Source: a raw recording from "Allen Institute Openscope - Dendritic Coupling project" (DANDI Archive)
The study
Awake, head-fixed mice, free to run on a wheel, watch Gabor-patch sequences and natural movies while two depths of a visual cortical area are imaged at once. The project asks whether coupling between apical dendrites and somata depends on how well visual input matches predictions.

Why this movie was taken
It is one of many recordings, not chosen for its content, and may be uneventful. Male mouse 690226 (Cux2-CreERT2;Camk2a-tTA;Ai93, 142 days), anteromedial visual area. GCaMP6f in layer 2/3 pyramidal neurons brightens as calcium rises with activity. Left panel: nominal depth 51 µm, aimed at apical dendrites, may include upper somata. Right: 169 µm, aimed at cell bodies. Contrast is fixed but set separately per panel; a bright cell can ghost at the same spot in the other panel. Habitual forward movies: 'worms' 0.7-9.7, 10.7-19.8 and 20.8-29.8 s; 'flower' 30.8-39.8 and 40.8-49.8 s; blank screen between. Running speed about 0 until 27.5 s, then 1-4 cm/s from 30 to 47.5 s, then 0. The excerpt spans 0-50.11 s in 160 frames, about 0.31 s apart, each averaging 3 raw frames (9.5 Hz), motion-corrected and denoised by the authors, trimmed and shrunk. Scale not recorded; orientation may be rotated or mirrored.

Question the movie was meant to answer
Which structures in each plane change brightness, when, and is there any relation to the movies, to running or to the other plane?

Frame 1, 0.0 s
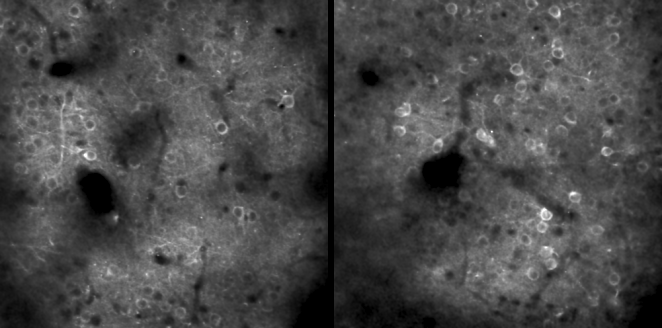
Layer 2/3 pyramidal neurons of anteromedial visual cortex gather input from other visual areas and from feedback on apical dendrites reaching toward the pia, while their somata, deeper down, sum it into spikes. Spikes open voltage-gated calcium channels, and dendrites can also admit calcium through NMDA receptors; GCaMP6f reports both, rising within tens to hundreds of milliseconds and fading over several hundred. The recording asks whether these two compartments change together as familiar movies start and stop and as the mouse begins to run.

Both planes hold cell bodies, seen as bright rings because the indicator fills cytoplasm but is largely kept out of the nucleus. The shallow plane is therefore not purely dendritic: it has scattered upper somata and thin processes, including a long dendrite near the large vessel, within a grainy neuropil of fine dendrites and axons. The deeper plane has many somata, a few with proximal processes. Blood vessels, which carry no indicator, stay dark, and shade the tissue beneath.

The mouse is still and the screen blank. Most rings are dim, consistent with sparse firing; the brightest deep cells, such as the pair beside the slanting vessel, may be active or simply express more indicator. One frame cannot tell.

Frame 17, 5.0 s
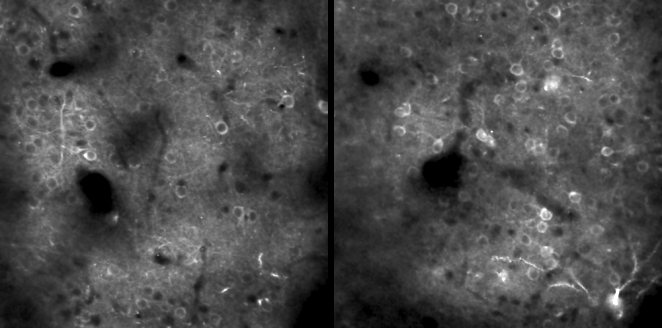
With the worms movie on since 0.7 s and the mouse still, a few neurons fire strongly, one after another rather than together at movie onset. In the shallow plane, a soma beside the large vessel fills with signal by 1.3 s and is nearly dim again by 2.5 s, when the long dendrite nearby lights up along its whole branched length. The dendrite then fades over about a second. The mismatched timing suggests they belong to different cells; I see no matching soma for the dendrite.

At 4.4 s a deep neuron takes up calcium through widely spread dendrites and a diffuse central mass, probably a soma just out of focus. Short shallow segments above it light in the same frame and could be its tuft. Its dendrites lose half their signal in about 0.3 s, while the centre is still bright at 5.0 s.

By then a corner neuron brightens through soma and dendrites, again with short shallow segments roughly above. Their shapes differ from the deep branches, so they are unlikely to be a ghost; they may be its apical tuft, invaded by backpropagating spikes or a dendritic calcium spike. The frames cannot order the compartments.

The pair beside the slanting vessel stays steady, favouring high indicator level over bursts.

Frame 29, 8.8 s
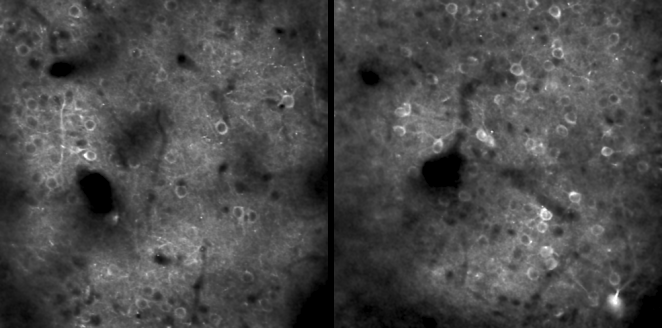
The corner neuron clears its calcium faster in its dendrites than in its soma, then fires again. Soma and branches peak at 5.4 s; by 5.7 s the branches and the shallow segments above have lost most of their signal while the soma is still bright. Thin dendrites have more membrane per volume, so pumps probably empty them sooner. At 7.6-8.2 s the soma brightens again, with its dendrites rising a little at the same moment, so renewed spiking, not slow clearance alone, keeps it bright at 8.8 s. The shared rise and decay fit one neuron and its tuft, but do not prove the link.

Elsewhere activity is brief and scattered. A deep soma just beyond the large vessel, which also flared at 2.5 s, peaks at 5.7 s and is back near its earlier level by 6.3 s, with no obvious shallow partner. Several thin shallow processes brighten at 7.2-7.6 s, about 6.5-6.9 s into the movie, followed by small segments at 8.2 s and a dendrite near the edge that fades by 8.8 s; no deep somata match them, and their parents may lie outside the field. The mouse is still, and a single showing cannot link these events to a stimulus moment.

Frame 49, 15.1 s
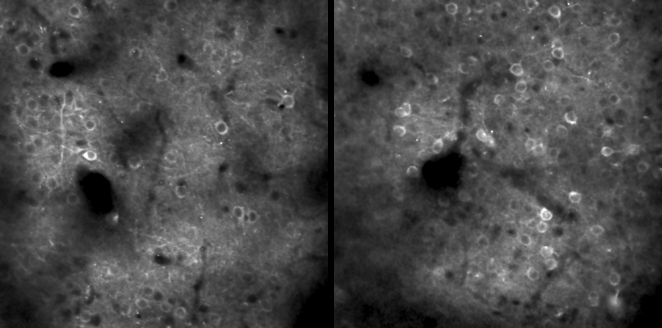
Shallow dendrites become active before a nearby deep soma does. Short shallow segments and two spots deeper down rise together from 10.1 s, during the blank, and hold a plateau for about two seconds. A deep soma with a process reaching toward one of the spots is flat until 11.7 s, fills at 12.0 s and stays bright at 12.9 s, after the segments have largely faded. A sustained dendritic event driving later firing would fit, but the segments may belong to another cell. Their onset precedes the movie's restart at 10.7 s, so the movie did not start it.

The long shallow dendrite relights through its branches at 12.0-12.9 s and is dim by 14.2 s. It peaked about 1.8-2.1 s into the first showing and 2.2 s into this one, so movie-locked drive is possible, though two events could coincide by chance.

The corner neuron also starts to rise in the blank, at 10.4 s, and peaks at 10.7 s with its dendrites and the same shallow segments that lit with it before. This repeat strengthens the case that they are its tuft. Its soma then dims slowly through 15.1 s. The mouse is still, so running explains none of this.

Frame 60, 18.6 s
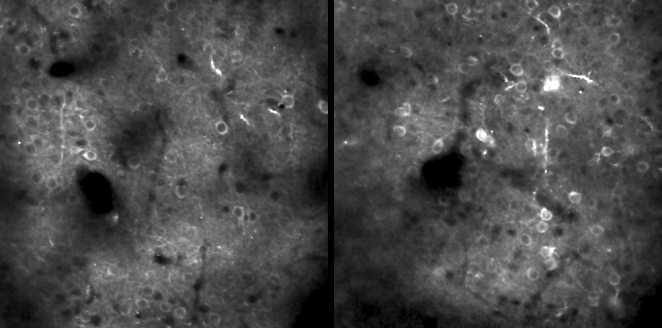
The deep neuron that lit its arbor at 4.4 s takes up calcium through it again, somewhat more strongly in its centre. It is inconspicuous at 18.0 s, yet from 18.3 s its central mass, probably the soma at or just outside the focal plane, and the spread dendrites around it brighten together and peak at 18.6 s. A spike burst backpropagating into the dendrites would fit. The same shallow segments as before light up above and to one side, with shapes that do not match the deep branches, so they are probably its tuft rather than a ghost; the repeated pairing strengthens that link without showing continuity. The rise is too fast here to say which compartment led. A deep soma beside the large vessel brightens at 18.3 s too; it did not do so with the first burst, so shared drive is not consistent.

Before that, firing is brief and solitary: the shallow soma by the large vessel flares at 15.4 s, and a deep soma near the upper vessel at 17.0-17.3 s, dim by 18.0 s. The arbor-wide burst comes about 7.6 s into this showing but 3.7 s into the first, so it is not locked to the movie, and the mouse remains still.

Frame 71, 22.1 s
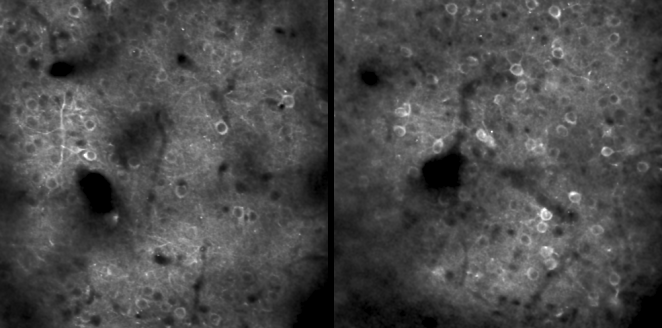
The long shallow dendrite may be starting to take up calcium again, 1.3 s into the third showing of worms. At 22.1 s its shaft is only slightly brighter than at 21.4 s, so this is at most the foot of a rise. Events began near this point in the first two showings, so a third would strengthen the case for drive locked to the movie. The soma by the large vessel does not change.

The bursting neuron meanwhile recovers: by 19.2 s most dendritic segments and the shallow ones above have faded, while its central mass stays bright until 19.9 s. This again fits faster clearance from thin processes. Of the two deep neighbours by the large vessel, one fired with that burst at 18.3 s and the other peaks alone at 19.9 s, so adjacent neurons fire independently.

A shallow edge soma brightens from 20.2 s, during the blank, and peaks at 20.5 s, so movie onset cannot have started it. It also rose across the previous gap, peaking at 10.1 s, but it fired at 4.1 and 17.6-18.3 s during the movie too, so it does not simply signal the blank. A deep soma flares alone at 21.4 s. The mouse is still.

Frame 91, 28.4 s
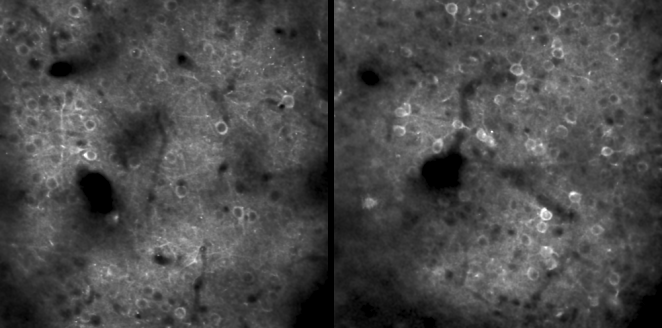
The long shallow dendrite reaches its strongest response at 23.0 s, 2.2 s into the third worms showing, when its whole shaft and side branches shine, before fading by 24.3 s. Three events at similar movie times make stimulus-locked drive more likely. The soma by the large vessel stays flat, so they are separate cells. A deep soma directly beneath the dendrite's bulge fills at 23.6-24.3 s, about a second after the dendrite began to rise, and fades by 25.2 s. It stayed silent during the dendrite's first two events, so it is not simply the cell whose spikes light this dendrite.

From 23.3 s a second set of shallow dendrites brightens together: a forked one near the upper vessel, a straight process ending in a knob and fine segments toward the edge. They peak at 23.6 s, rise again at 25.2 s and decay together, as one neuron's tuft or a co-driven group would, with the mouse still.

At 27.1-27.4 s a deep edge neuron fires into its dendrites with one of the slanting-vessel pair, just before the wheel moves. Thin shallow processes that lit 6.5-7.5 s into the first showing relight at 27.4-27.7 s, 6.6-6.9 s into this one. By 28.4 s neither plane has brightened broadly.

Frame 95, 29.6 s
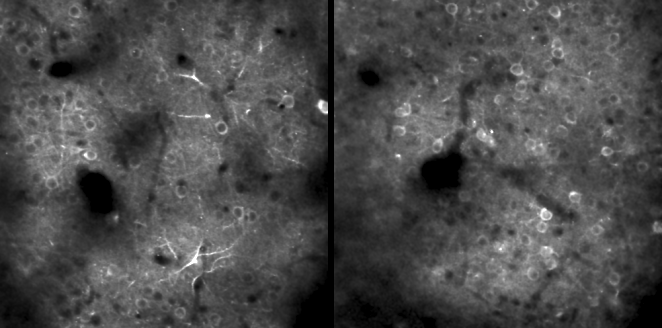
Several shallow dendrites take up calcium together by 29.0 s. A forked dendrite near the upper vessel, a straight process ending in a bright knob and fine segments toward the edge peak at 29.3 s, with an edge soma that was faint at 28.7 s. The same dendrites lit together, more weakly, at 23.6 and 25.2 s while the mouse sat still, so the wheel's first small movement is not required. Their shared time course suggests one neuron's tuft or a co-driven group. In other work, in layer 5 of primary visual cortex, running raised tuft activity without changing its coupling to the soma [PMC6974354]; arousal could add to the size of this event, but one onset cannot show that.

The fine segments are fading by 29.6 s, just as a thick, star-shaped dendrite, rising slowly since 29.0 s, becomes bright. Its branches radiate from a solid centre with no visible nucleus, probably an apical trunk splitting into its tuft, though the top of a soma just below the plane could look similar.

The deep plane shows no matching burst: only an edge soma and a small spot brighten, while a diffuse edge soma dims. The parent somata may lie outside the imaged plane. The shallow neuropil does not brighten broadly.

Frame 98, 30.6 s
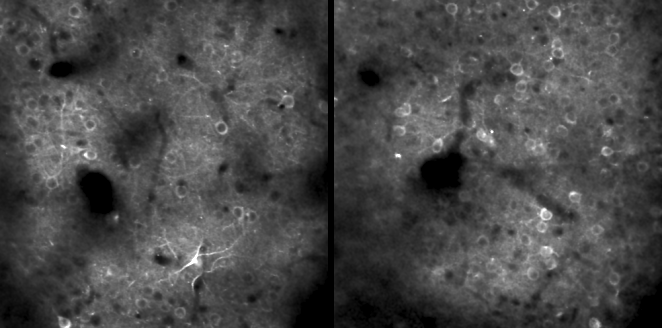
The shallow dendrites are mostly clearing their calcium as the worms movie ends at 29.8 s. Sustained forward running is only just beginning, so it does not hold the cluster up. The forked dendrite, the straight process and the fine segments dim from 29.6 s and are weak by 30.6 s. The bright edge soma falls over the same second to a faint ring. Some of this decay began before the screen went blank, so movie offset is not needed to explain it.

The star-shaped dendrite behaves differently: its centre and main branches stay bright through 30.6 s, and only its finer branches weaken. Its thick centre may clear calcium slowly, or repeated spikes or synaptic input may be refilling it.

New activity stays scattered. In the deep plane, a diffuse body near the edge brightens at 29.9 s and then fades, and a short process lights at 30.3 s. A shallow soma at the lower edge lights from 29.9 s, and a deep one by 30.6 s. They occupy different spots, so neither is the other's ghost. Both precede flower onset.

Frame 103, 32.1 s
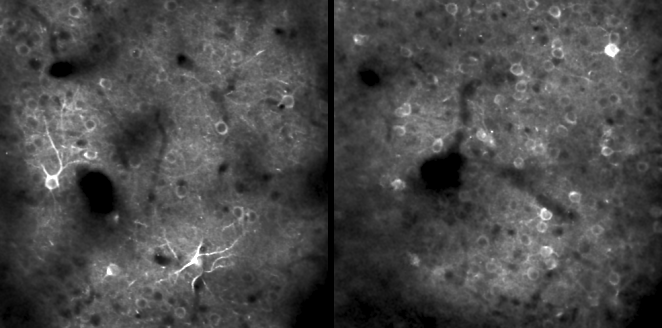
Several neurons fire strongly within about 1.3 s of flower onset, in both planes, while the mouse keeps running. A deep edge soma, faint until 31.5 s, fills solidly by 31.8 s as fine dendrites around it stand out, then stays bright while they weaken, consistent with a spike burst. A short shallow process nearly above it is visible by 31.5 s and peaks at 31.8 s. It could be part of that neuron's apical dendrite, but that spot also lit at 29.3 s without the deep soma, and a shallow soma beside the upper vessel peaks with it at 31.8 s, so its parent is uncertain.

At 32.1 s a shallow soma beside the large vessel brightens together with its visible dendrites, nearly all between consecutive frames. Here soma and dendrite plainly belong to one cell, though their order is too fast to resolve. A faint, diffuse deep patch nearby could be partly crosstalk.

The star-shaped dendrite's finer branches brighten again by 32.1 s, favouring renewed calcium entry over slow clearance alone. A lower shallow soma is also bright at 31.8-32.1 s. Flower onset and running overlap, so neither can be credited.

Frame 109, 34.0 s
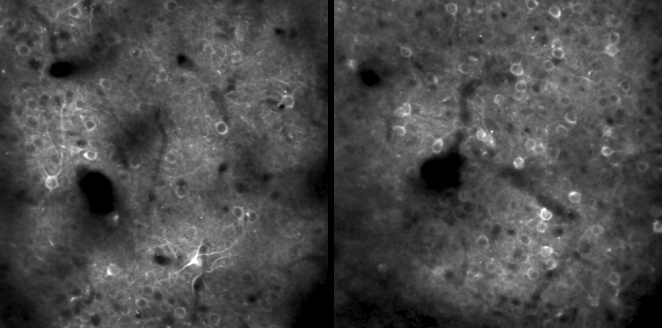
The shallow neuron beside the large vessel completes a strong calcium event. Its dendrites are already bright at 32.1 s, while its soma is still a ring; by 32.5 s the soma looks solid, with signal spreading over the nucleus. From 32.8 s the dendrites fade before the soma, which is a dim ring by 34.0 s. Greater membrane per volume in the dendrites could explain both the earlier rise and the faster clearance without dendritic initiation. A deep patch at the same spot appears at 32.5 s and fades with it, so it is probably a ghost; the patch noted at 32.1 s is slightly offset and may be a separate cell.

The deep edge neuron brightens its dendrites again at 33.1 s, suggesting another burst, and the shallow process above it relights too. The shallow soma beside the upper vessel refires at 33.4 s, so the process still has two candidate parents. A deep soma beyond the upper vessel peaks at 32.5 s and fades within a second.

The star-shaped dendrite's finer branches fade after 32.5 s while its centre persists. A lower shallow soma dims, then refires, peaking with a process at 33.4 s. Running and flower continue, so these staggered bursts cannot be assigned to either.

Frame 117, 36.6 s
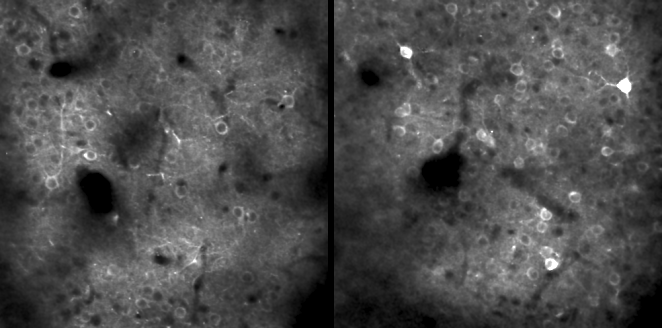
Three widely separated deep neurons fire hard within about half a second, the most synchronous somatic activity so far. A second edge neuron, distinct from the one that burst at 31.8-33.4 s, is a dim ring until 35.9 s, is bright around a still-dark nucleus by 36.2 s and solid by 36.6 s, with branched dendrites shining: probably a strong spike burst. The neuron near the upper vessel, which fired at 34.3-34.7 s, also surges with its process, and a lower soma joins at 36.6 s; a few other deep cells, including the first edge neuron, brighten weakly. Shared visual drive or running-related arousal could align them, but so could chance.

In the shallow plane, short dendritic segments near the centre appear faintly by 36.2 s and brighten by 36.6 s, in step with this burst. None lies directly above those three somata, so their parent is unknown.

The deep soma that followed the shallow segments at 12.0 s fires again at 34.0-35.6 s while those segments stay dark, so it can fire without them and they may not be its tuft.

The star-shaped dendrite finally clears, fading from 35.6 s to faint by 36.6 s although running and flower continue. The shallow soma beside the large vessel rises again at 35.0-35.3 s.

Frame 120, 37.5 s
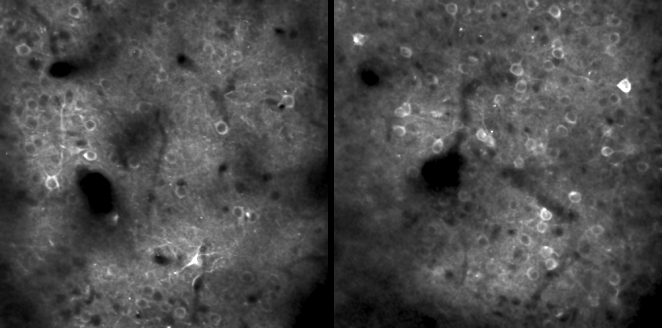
The synchronous deep burst breaks up within about half a second, so the shared activity was a brief pulse. The neuron near the upper vessel is already much dimmer by 36.9 s and a ring by 37.2 s, with its process gone. The lower soma is still at its peak at 36.9 s and then dims through 37.2-37.5 s. The edge neuron stays solid until 37.2 s while its dendrites fade, then its soma starts to dim, probably because it fired more or longer. The central shallow segments fade with the burst and are gone by 37.2 s.

Calcium then enters other cells. A deep soma just beyond the upper vessel appears faintly at 36.9 s and is bright by 37.2 s, with no evident shallow partner; a soma in that place also fired at 32.5 s. The star-shaped dendrite recovers from 37.2 s and by 37.5 s shines into its branches, as the lower deep soma nearby is already dimming. That order argues against simple backpropagation from that soma. A shallow soma near the large vessel also brightens by 37.2-37.5 s. Flower and running continue, so neither explains these opposing changes.

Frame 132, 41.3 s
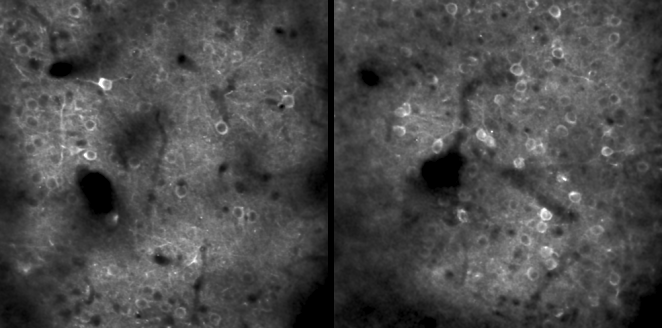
Both planes quieten while the mouse keeps running, then several neurons fire soon after the flower movie restarts at 40.8 s. The deep edge neuron, solid at 37.5 s, is a ring by 38.1 s and keeps fading, so its earlier brightness was mostly calcium, not high expression. The star-shaped dendrite clears more slowly, with its centre still bright at 38.1 s and weak by 38.8 s. A few brief events follow, but both planes are nearly quiet by 39.4 s, before the movie ends, so neither movie offset nor a stop in running explains the lull.

From 41.0 s, within about 0.2-0.5 s of the second onset, three scattered deep somata that were dim at 40.7 s brighten, peaking at 41.3 s. None of them fired at this point in the first showing, so a reliable onset response is unlikely. A shallow soma beside the upper vessel, already active at 38.1-38.8 s, refires with its processes lit on both sides, probably a spike burst invading its dendrites. It also fired about 1.0 s into the first showing, so onset drive is more plausible there, though it fires at other times too and most cells stay unchanged.

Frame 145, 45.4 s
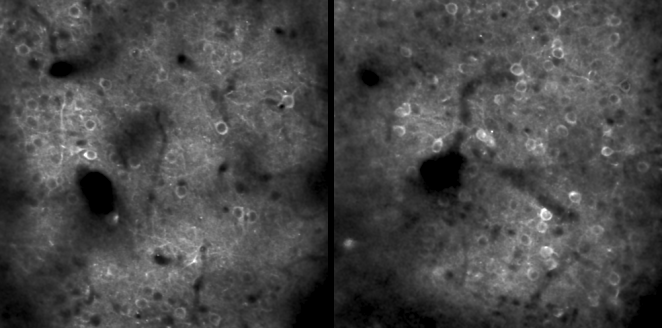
The shallow neuron beside the upper vessel completes its burst and then clears its calcium. By 41.9 s its soma is solid and its dendrites still shine. At 42.5 s the dendrites have mostly faded while the soma remains bright, and by 44.1 s only a faint ring is left, again with thin processes clearing first. No matching deep soma lights up, so crosstalk does not explain it.

The three deep somata seen at 41.3 s dim by 42.2 s, so their shared activity was brief. Others then take turns: one near the edge at 41.9-42.5 s, another alone at 44.1 s, and a diffuse corner body at 44.8-45.4 s. A thin shallow process at 41.9-42.5 s is the one that lit at 31.8, 33.1 and 38.4 s. The deep edge neuron beneath it is silent now and was at 38.4 s, while the shallow upper-vessel soma fired close to it all four times, so the deep neuron is a less likely parent. Another process lights at 43.5 s.

The large-vessel soma that burst 1.3 s into the first flower showing stays quiet at this point in the second, weakening a stimulus lock. Both planes grow quieter while flower and running continue, so neither alone sustains activity.

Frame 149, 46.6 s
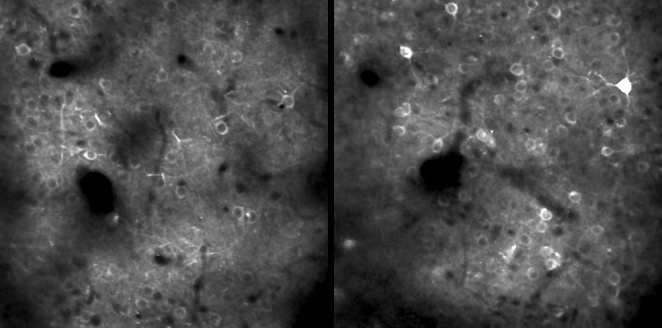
Neurons in both planes fire in a tight cluster again, at nearly the same point in the flower movie as the 36.2-36.6 s burst. A deep edge neuron, a dim ring at 46.0 s, is filled by 46.3 s and brighter by 46.6 s with its dendrites shining, probably a strong spike burst. A neuron near the upper vessel rises with it and shows its process by 46.6 s, when a lower cell and another soma at the top edge join. Three of these positions match the earlier trio, though the lower cell is much weaker this time and a neighbour of it is brighter; two cells that rose weakly at 36.6 s also return.

The forked shallow segments near the centre that lit at 36.6 s reappear by 46.3 s and strengthen by 46.6 s, so they repeat with the somata; their order is unresolved and their parent remains unknown.

The onsets are about 5.4 and 5.5 s into the two showings, so shared drive tied to a movie moment now looks more likely than chance, though two repeats are not proof. Running continues during both, so it could modulate the response but does not explain this timing.

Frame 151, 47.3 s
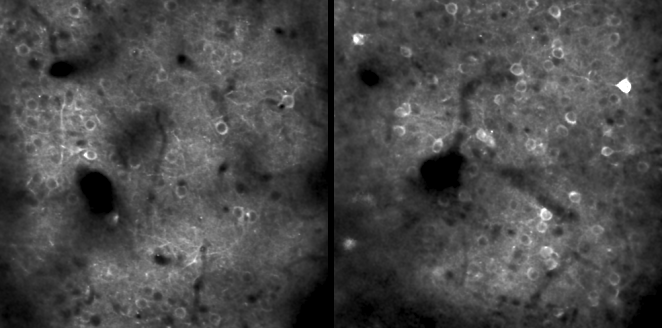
The deep neurons are repeating a short sequence, not just a single shared burst. The cell near the upper vessel dims to a ring by 47.0 s and loses its process, while the lower cell is still visible and has faded by 47.3 s. As they clear, a deep soma just beyond the upper vessel appears at 47.0 s and is brighter by 47.3 s, with no evident shallow partner. A soma in that place lit up about 6.1 s into the first flower showing; this one does so about 6.2 s into the second. A repeated order of cells strengthens the case for drive tied to successive movie moments. The repeat is partial, however: the same soma also fired at 32.5 s, 1.7 s into the first showing, and was silent at that point in the second.

The edge neuron's soma stays solid while its dendrites fade, again fitting faster clearance from thin processes. The forked shallow segments weaken at 47.0 s and vanish by 47.3 s, so they follow the burst's time course, but their parent is still unknown. Running has not yet stopped, so its end does not explain the decay.

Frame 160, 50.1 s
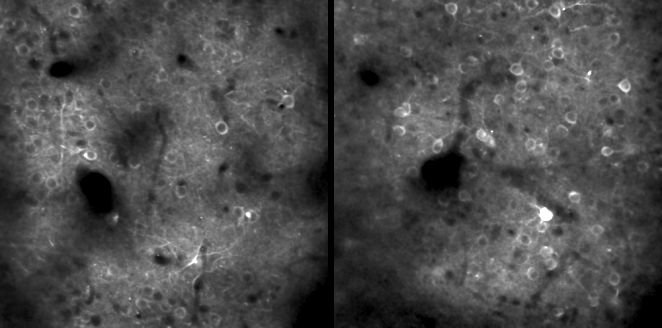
The edge neuron ends its burst on nearly the same schedule as in the first flower showing: solid at 47.3 s, it is a ring by 47.9 s, about 7.1 s into the movie against 7.3 s before. Running stops at about 47.5 s this time but continued then, so movie timing explains the decline better. Its tail differs: it brightens again modestly from 48.8 s, where it kept fading before. The soma beyond the upper vessel fades by 48.5 s.

Activity continues without running. The star-shaped dendrite brightens from 47.6 s and still shines through its branches at 50.1 s, outlasting its first-showing response, so that repeat is loose at best.

A deep neuron at the top edge fires at 49.2-49.8 s, and the upper cell of the slanting-vessel pair then fires its strongest burst, filled by 49.8 s and brighter at 50.1 s with dendrites lit. These two also fired together at 27.1-27.4 s, so they may share input. A small shallow body peaks at 49.8 s, displaced from both, so it is no ghost. These rises are under way as the movie ends, so offset need not trigger them. Long processes of another top-edge neuron light only at 50.1 s, after offset; one event cannot establish an offset response.

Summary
Layer 2/3 pyramidal neurons sum input on dendrites and fire spikes from their somata, and calcium entry in either compartment brightens GCaMP6f. Here most cells remained dim rings while a few took turns firing in brief bursts. During worms, with the mouse still, one long shallow dendrite lit at 2.5, 12.0-12.9 and 22.7-23.0 s. A deep neuron lit much of its arbor at 4.4 and 18.6 s, each time with the same shallow segments. Several shallow dendrites lit together at 23.6 and 25.2 s at rest and more strongly at 29.0-29.6 s. During flower, a shallow neuron filled its soma and dendrites at 32.1-32.5 s. Deep neurons fired together at 36.2-36.6 s and again at 46.3-46.6 s, each time followed by a soma beyond the upper vessel. After running stopped, one slanting-vessel neuron fired strongly from 49.8 s. Calcium usually left thin dendrites before somata, and neither plane brightened as a whole.

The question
The movie answers this partly. Scattered somata and dendrites clearly change in both planes, at the times above. Relation to the movies is suggestive: the long dendrite peaked about 2 s into all three worms showings and was silent at that point in flower, some thin shallow processes repeated near 6.6-7.5 s into the first and third, and the deep cluster began about 5.4 s into both flower showings. Many other events did not repeat, and some began in the blank. Running shows no clear effect: the dendrites active near its onset had already fired together at rest, both planes were nearly quiet at 39.4 s despite it, and firing continued after it stopped. Between planes, the best evidence is repetition: the corner neuron (5.0-5.4 and 10.7 s) and the 4.4 and 18.6 s neuron each lit with the same shallow segments twice, as soma and tuft would, though continuity is unseen. A process above a deep edge neuron failed this test, lighting at 38.4 and 42.2 s without it. Some shallow dendrites lit without a visible deep partner.

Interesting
First, a deep ensemble seems to fire in order: three neurons near 36.6 and 46.6 s, then another at 37.2 and 47.3 s. This may encode successive moments of the movie. Confidence is moderate, with only two showings. In a recording from another, resting mouse, one neuron fired 1.5-1.9 s after the onsets of three different movies, so a fixed latency need not mean movie content. Many repeats, plus shuffled-frame movies, would test it.

Second, the star-shaped dendrite, probably a trunk dividing into a tuft, holds calcium for seconds and relights with no identified active soma (29.6-35.3, 37.5 and 47.6-50.1 s). It might sustain dendritic spikes, or simply follow a parent out of view. Confidence is low. Tracing the parent in a volume stack and imaging it simultaneously, with local NMDA-receptor block, would help.

Third, dendrites empty before somata in several neurons (4.4-5.7, 18.6-19.9, 32.8-34.0 and 41.9-42.5 s): half-decay about 0.2-0.7 s against 0.7-1.4 s, although the brightest somata saturate the display, which lengthens theirs. Greater membrane per volume probably explains this, though prolonged somatic firing could too. I am confident of the pattern, less of the cause. Faster imaging with simultaneous somatic electrical recording would separate them.

